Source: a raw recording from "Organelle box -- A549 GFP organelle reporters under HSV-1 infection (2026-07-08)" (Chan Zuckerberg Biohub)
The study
Live A549 human lung adenocarcinoma cells, each well carrying one GFP organelle marker, were filmed uninfected or after adding mCherry-tagged herpes simplex virus 1 (HSV-1) at MOI 3. The collection allows organelles, cell shape and nuclei to be compared with and without infection.

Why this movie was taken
It is one of 18 uninfected control fields (wells A1, D1) for the SEC61B marker; 32 infected fields (wells B1, C1) are the comparison. It was not chosen for what it shows and may be uneventful. Four panels show one field: top left, GFP-SEC61B (endoplasmic reticulum), maximum projection that may not span the whole cell depth; top right, label-free phase, one plane; bottom left, the virus's mCherry channel, one plane (no virus was added here); bottom right, Hoechst (DNA), one plane. Spinning-disk confocal, 0.351 µm per pixel. Seven frames, at 0, 3, 6, 9, 12, 15 and 18 h after virus was added to the infected wells. Contrast is fixed, gamma 0.7; bright parts can saturate. Bleaching, drift and focus are uncorrected. Cells can move, divide or detach unseen between frames, and fields of one well may overlap.

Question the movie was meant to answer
Without virus, what changes, if any, occur over 18 h in the cells' number, shape, ER signal and nuclei?

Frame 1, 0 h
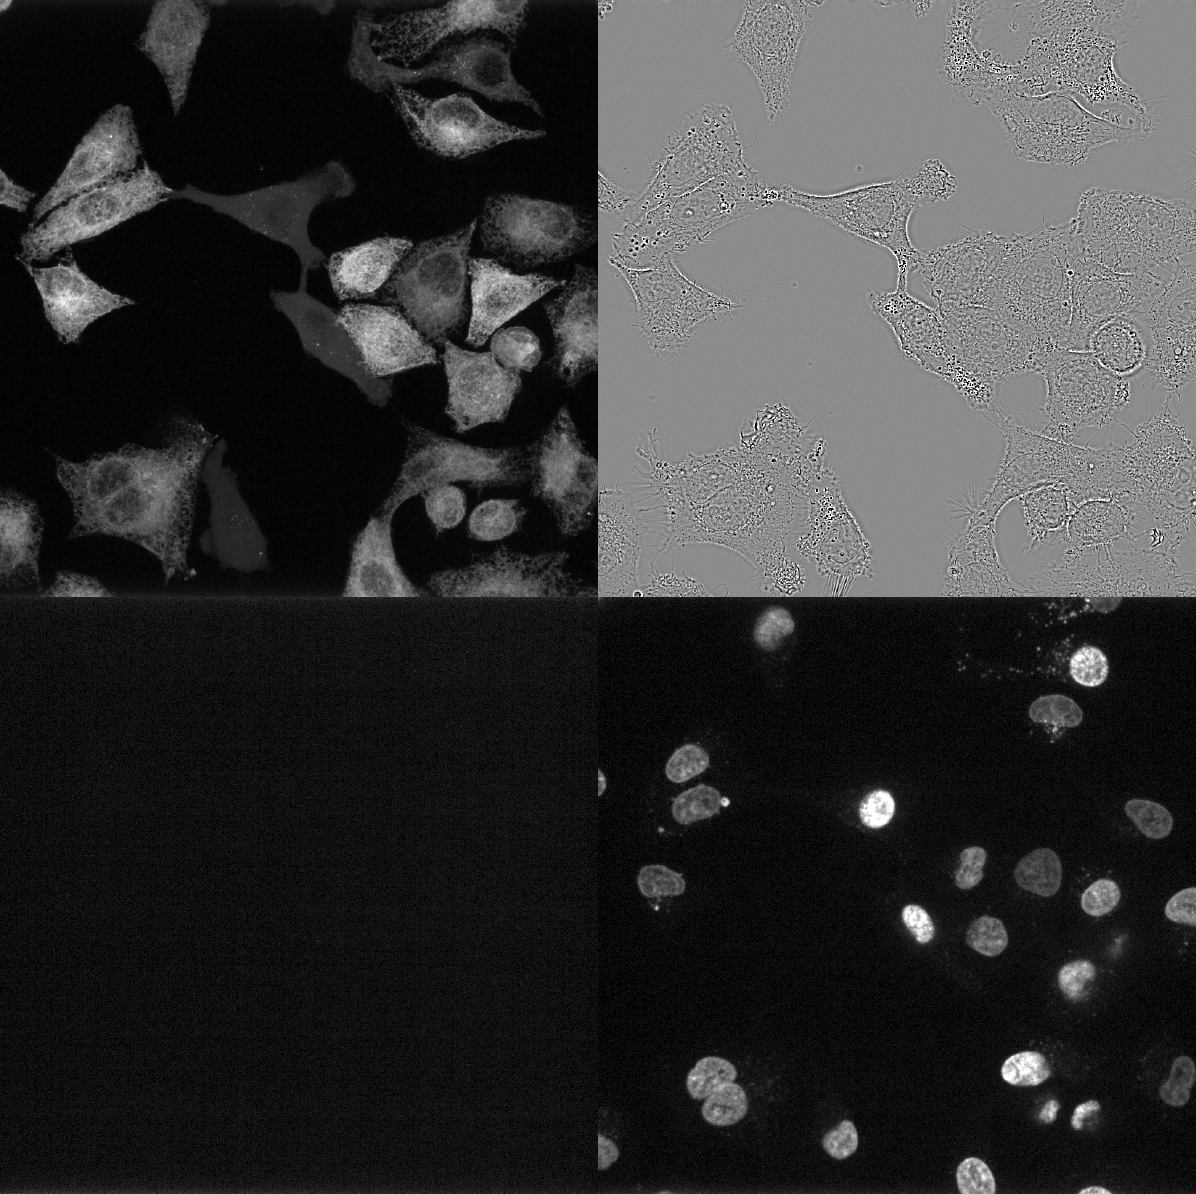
These A549 cells are epithelial tumour cells spreading and growing on a surface with open space. SEC61B is a tail-anchored subunit of the Sec61 translocon, the channel through which new secretory and membrane proteins enter the ER, so GFP-SEC61B outlines the ER sheets, tubules and nuclear envelope. With no virus added, the movie tests what growth, migration and division alone do to the features compared in infected wells.

At 0 h most cells are attached and spread, some alone and others in contact as loose islands. Their ER is dense around the nucleus and opens into a fine peripheral network, best seen in a large cell with two adjoining nuclei, probably binucleate. Three cells instead show weak, even GFP-channel signal with scattered puncta and no network; they probably lack the reporter and show autofluorescence, although their condition could also differ. Hoechst staining varies, and two of the brightest nuclei belong to these cells, so brightness alone does not measure DNA content.

The population is probably cycling: two small, rounded neighbours with compact nuclei look like recent daughters, and another rounded cell, its DNA blurred out of plane, could be entering or leaving mitosis. The mCherry channel shows only background, as expected.

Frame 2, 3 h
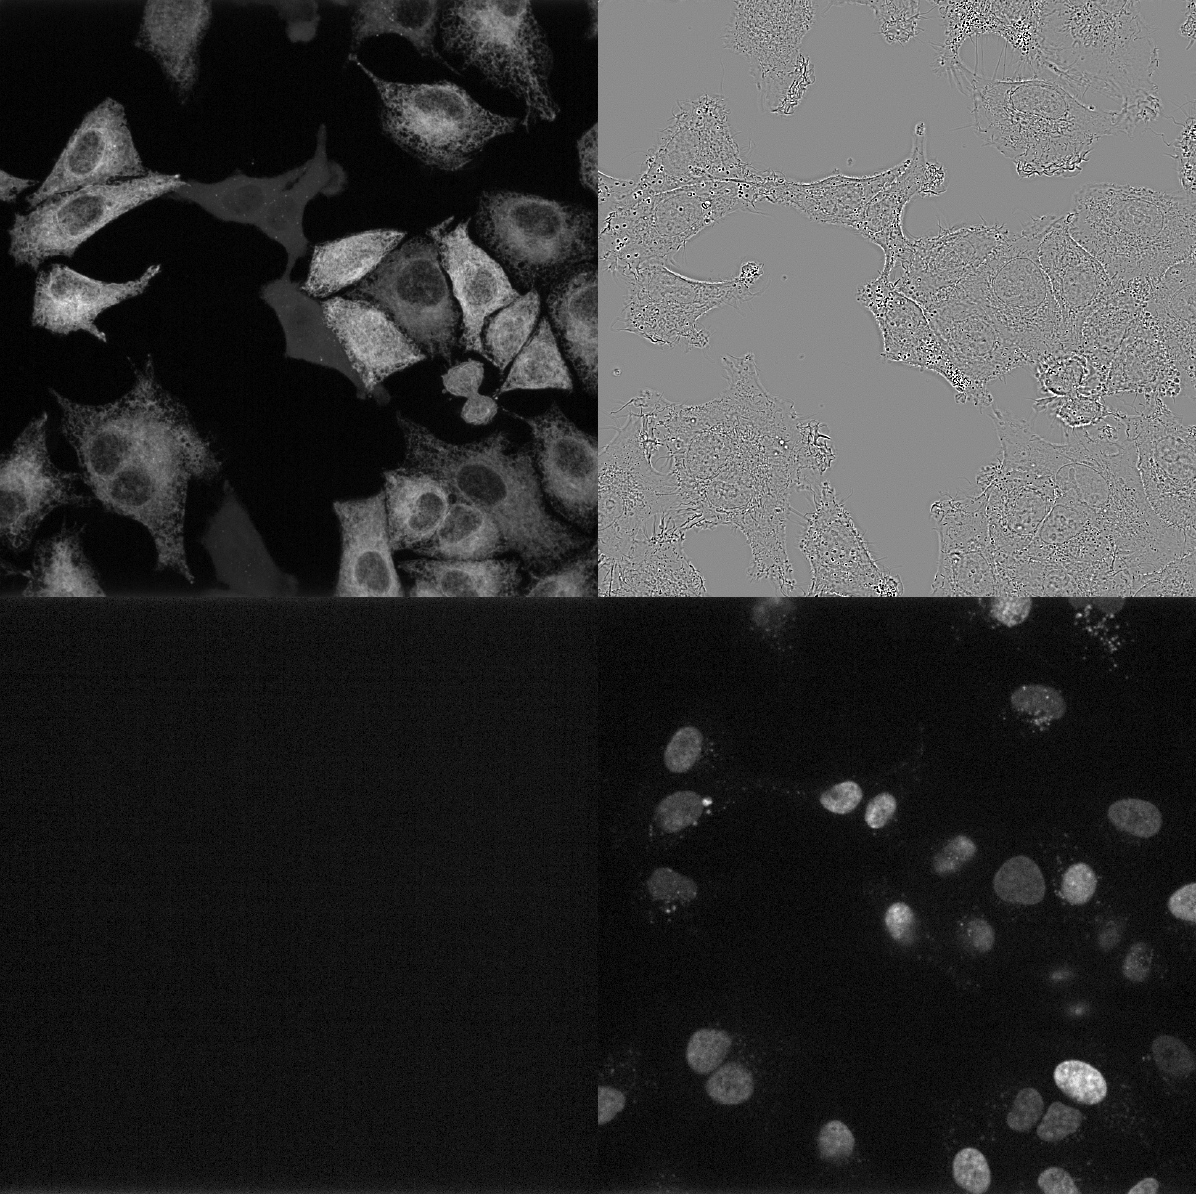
The uninfected population is actively dividing, with probably three divisions in 3 h. Beside the right-hand island, the rounded cell with out-of-plane DNA has apparently been replaced by two flattened cells with separate nuclei, so it was probably in mitosis at 0 h. Its polygonal neighbour has probably rounded and divided too: a pair joined at a narrow waist, with small compact DNA masses, now occupies its place, as in late cytokinesis, and both halves carry SEC61B-marked ER.

The upper reporter-weak cell had one very bright nucleus and now contains two of similar size. It probably went through mitosis, and a dark gap and a phase-visible edge run from its upper margin toward the nuclei, so cytokinesis may already be well advanced. This favours missing reporter over poor health. The dimming of its nuclei is no evidence by itself, because Hoechst fell across the population.

The small rounded pair has spread, with ER surrounding each nucleus, supporting recent daughters re-entering interphase. The large cell keeps two nuclei in one continuous ER, strengthening the binucleate reading. Other cells change shape and extend protrusions, as in migration. Sharper nuclear outlines in the ER across many cells may partly reflect focus; mCherry stays at background.

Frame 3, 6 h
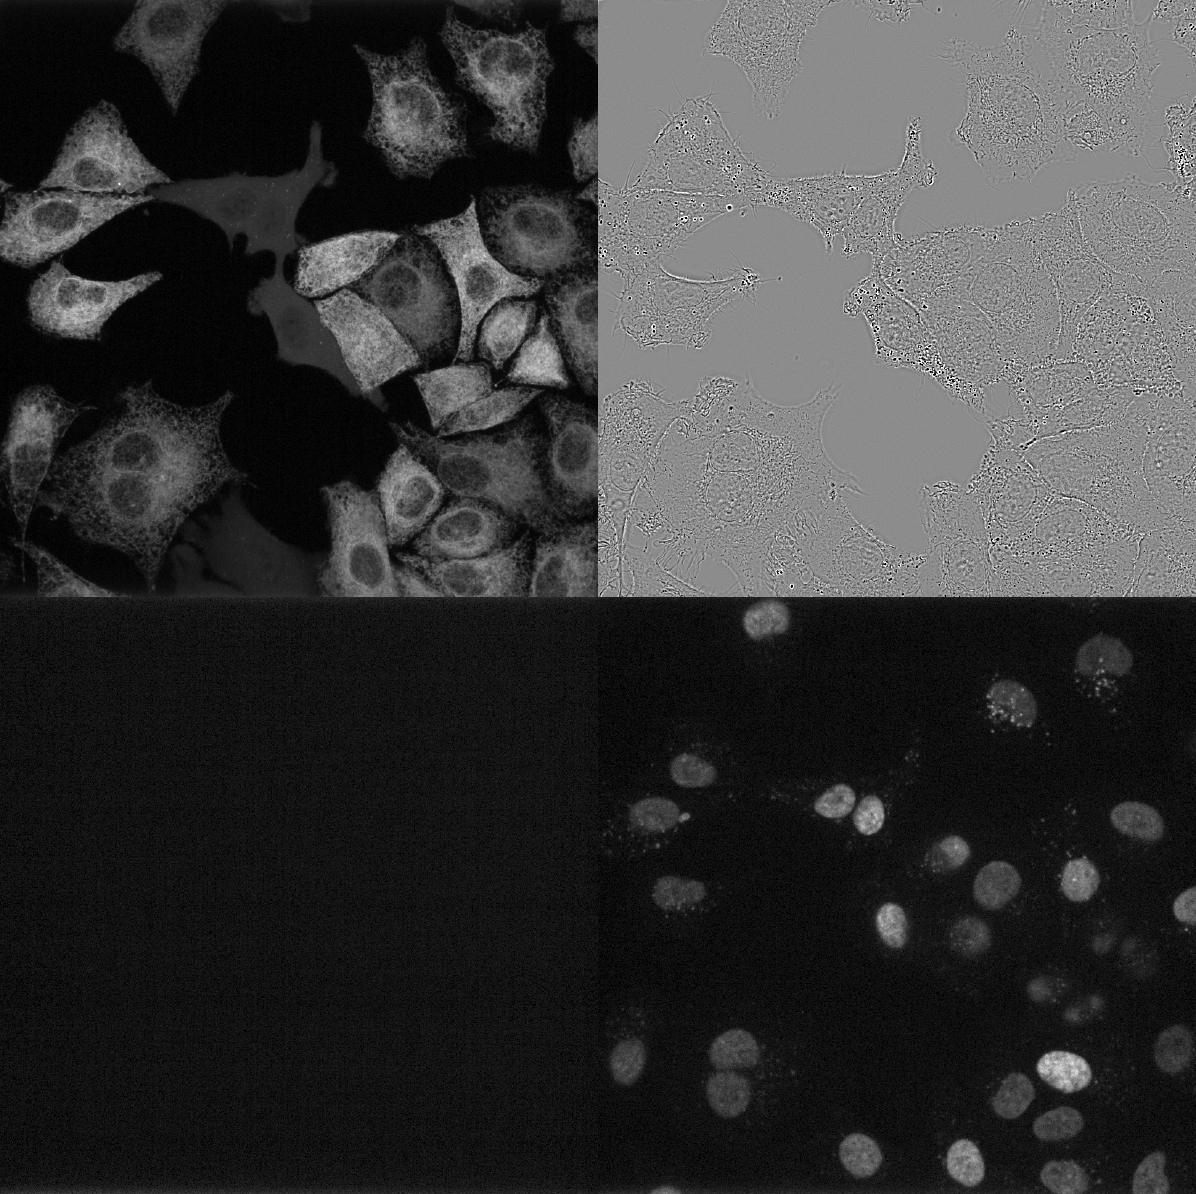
The daughters of the latest division have left mitosis and reattached. The waisted pair beside the right-hand island is now two flattened cells pressed along a shared border, each filled with SEC61B-marked ER. Their DNA remains dim and soft in the single Hoechst plane, probably because they are still taller than their neighbours. No new rounded mitotic cell is visible, though a division could be missed between frames. The small lower pair has separated further, each cell with its own ER rim around the nucleus, as expected of daughters.

The upper reporter-weak cell still holds two nuclei in what looks like one body, so incomplete cytokinesis is possible, although closely overlapping daughters cannot be excluded. Only a narrow bridge connects it with the reporter-weak cell below.

Elsewhere, migration dominates: the large binucleate cell has spread, its peripheral ER mesh extending with it, while an upper-right cell has withdrawn its long processes. ER continuity persists through these shape changes, with no obvious cell loss; mCherry stays at background.

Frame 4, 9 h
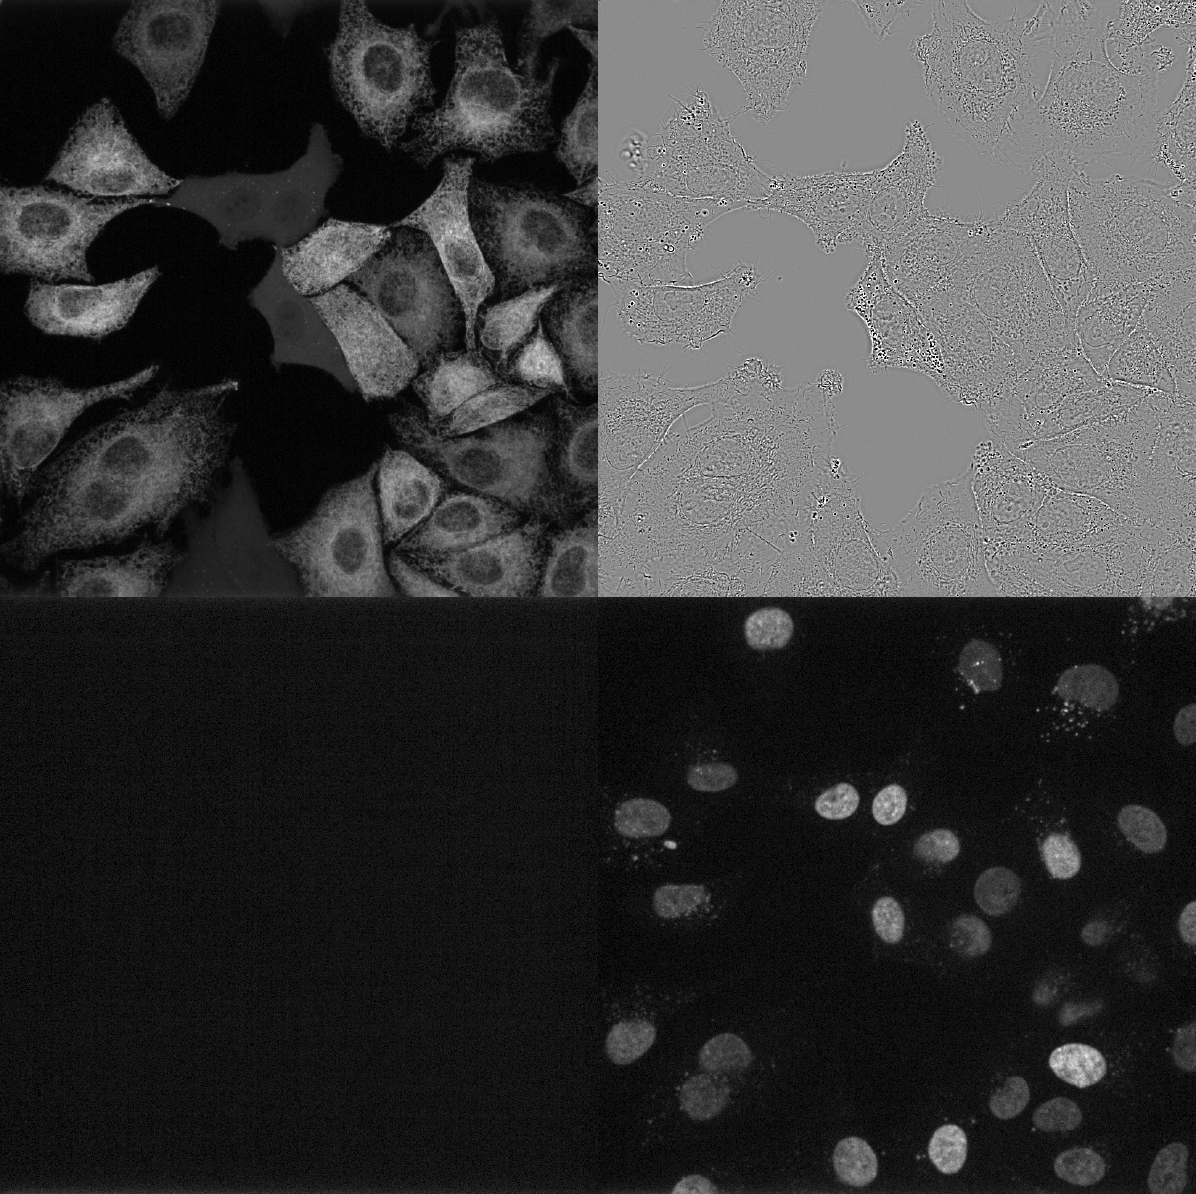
The uninfected cells are now mainly migrating and spreading, with no new mitotic cell visible. The large binucleate cell has elongated, but its nuclei remain together in one continuous ER, so its network is being remodelled with the cell rather than breaking up. Its neighbour extends a long ER-containing process. In the right-hand island, a branched cell has become spindle-shaped, its nucleus shifting forward and a thin tail behind, as expected when adhesions at the rear release slowly.

Both recent daughter pairs beside that island still have dim, soft DNA in the single plane, so they are probably still taller than their neighbours. The upper reporter-weak cell's two nuclei have moved apart within an apparently unbroken outline, leaving incomplete cytokinesis or overlapping daughters unresolved.

Hoechst puncta persist beside several nuclei, probably dye in lysosomes; without virus, they are not an infection sign. Cells cross the field edges, so small count changes need not mean division or loss.

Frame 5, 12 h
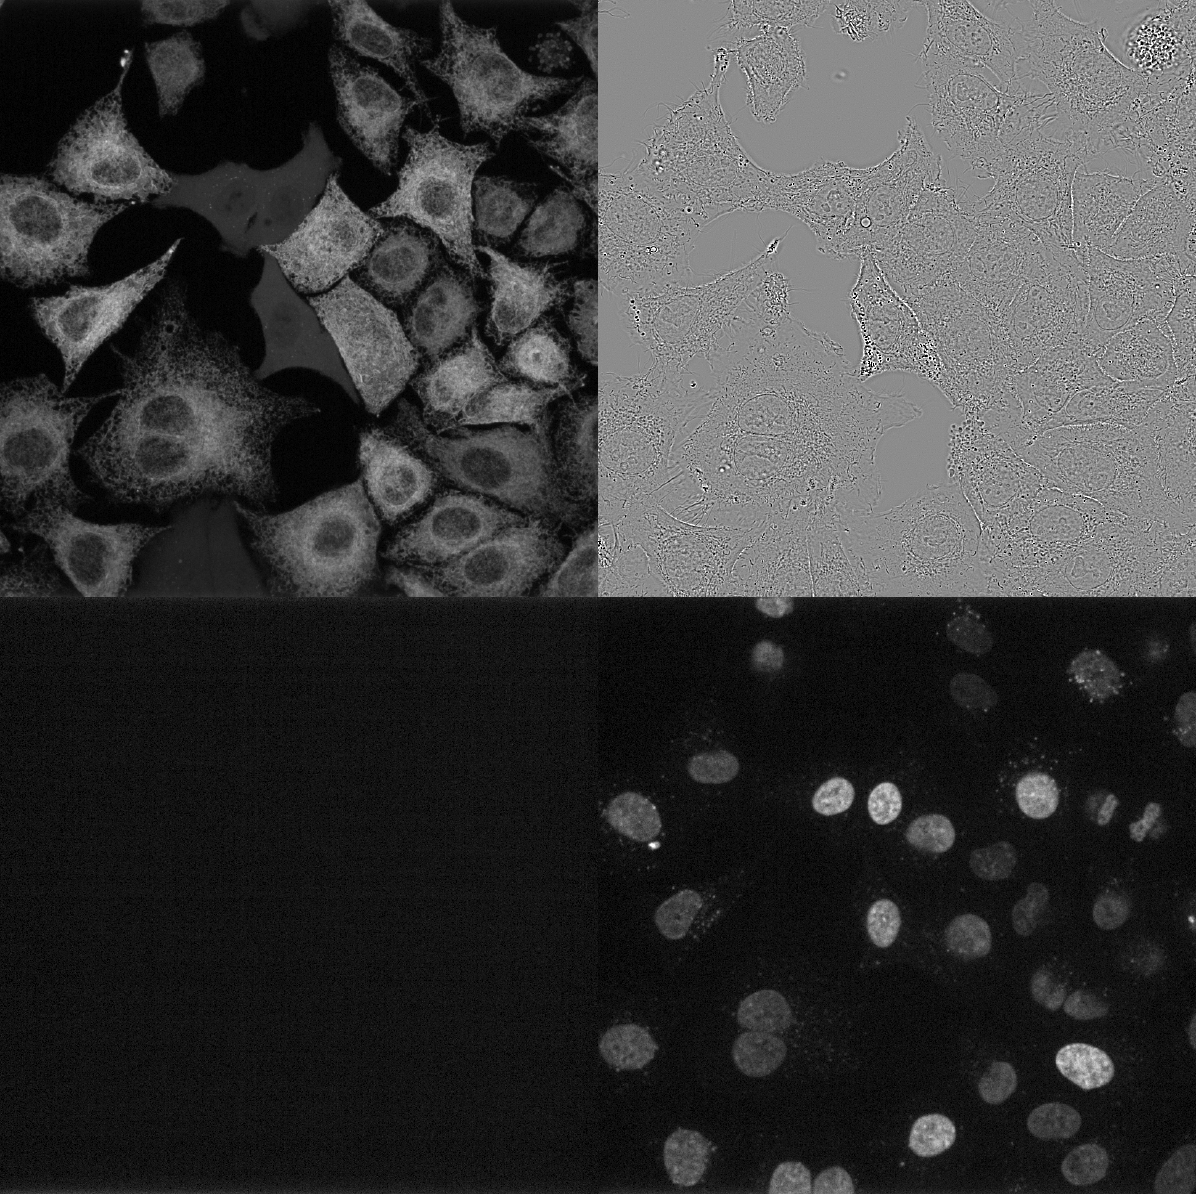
The uninfected population is dividing again, with probably three divisions since 9 h. In the right-hand island, one broad cell has been replaced by two small neighbours with compact, bar-like DNA, as in late telophase or very early G1. Another has given way to two cells with smaller nuclei, already ringed by ER, so it probably divided earlier in the interval. Near the upper edge, one cell with a large nucleus has probably become two facing cells with smaller nuclei. A small compact cell at the top could be another daughter, although its unequal neighbour may have come from outside the field. All these cells carry SEC61B-marked ER.

One older daughter pair now has clearer nuclei, as expected if the cells are flattening; in the other pair, one remains dim. The upper reporter-weak cell has a dark slit, about 8 µm long, between its nuclei, perhaps daughters separating, though a vacuole is possible.

The large binucleate cell has fanned into open space, its ER mesh extending with it, while the spindle-shaped migrator has broadened. Near the upper-right corner, a rounded, granular cell with weak, punctate GFP and faint DNA may be dying; mCherry remains at background, so some such loss could occur without virus.

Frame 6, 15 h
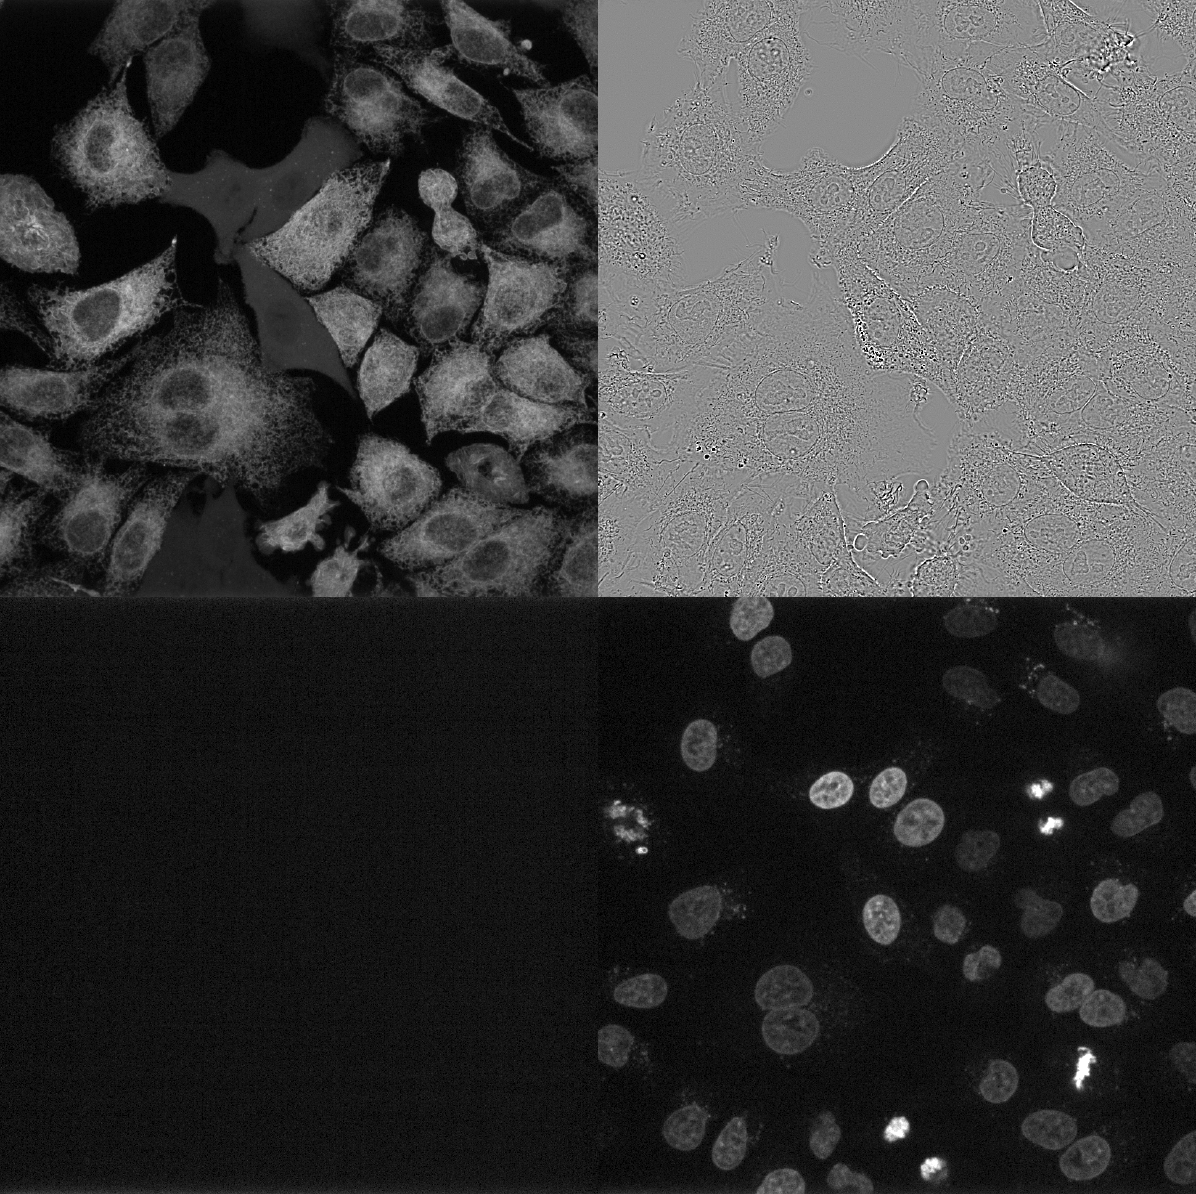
The uninfected population is in a burst of division, with four cells in mitosis or cytokinesis and about five others probably divided since 12 h. The left-edge cell has a ragged chromosome ring, as in prometaphase. A reporter-dim cell in the right-hand island has a bar-like metaphase plate from which ER is excluded. The spiky cell above is now a waisted pair with two compact DNA masses, in late cytokinesis, and a broad lower cell has become two blebbing bodies, each with compact DNA. Blebbing can mean death, but paired chromatin favours division.

Five places have probably gone from one nucleus to two smaller ones: beside the middle reporter-weak cell, at two spots in the lower left, near the upper right, and in the lowest reporter-weak group. In the first four, the pair together holds nearly the DNA signal of the earlier nucleus. Three of the four cells still dividing had bright Hoechst nuclei at 12 h, but the upper reporter-weak nuclei were about as bright without dividing, so brightness does not establish G2.

The 12 h telophase pair now has larger, indented nuclei rimmed by ER, as in early G1. The slit between the upper reporter-weak nuclei is longer and reaches the cell margin, favouring two daughters. The granular cell has become ragged debris, supporting death. The binucleate cell has spread without dividing; mCherry stays at background.

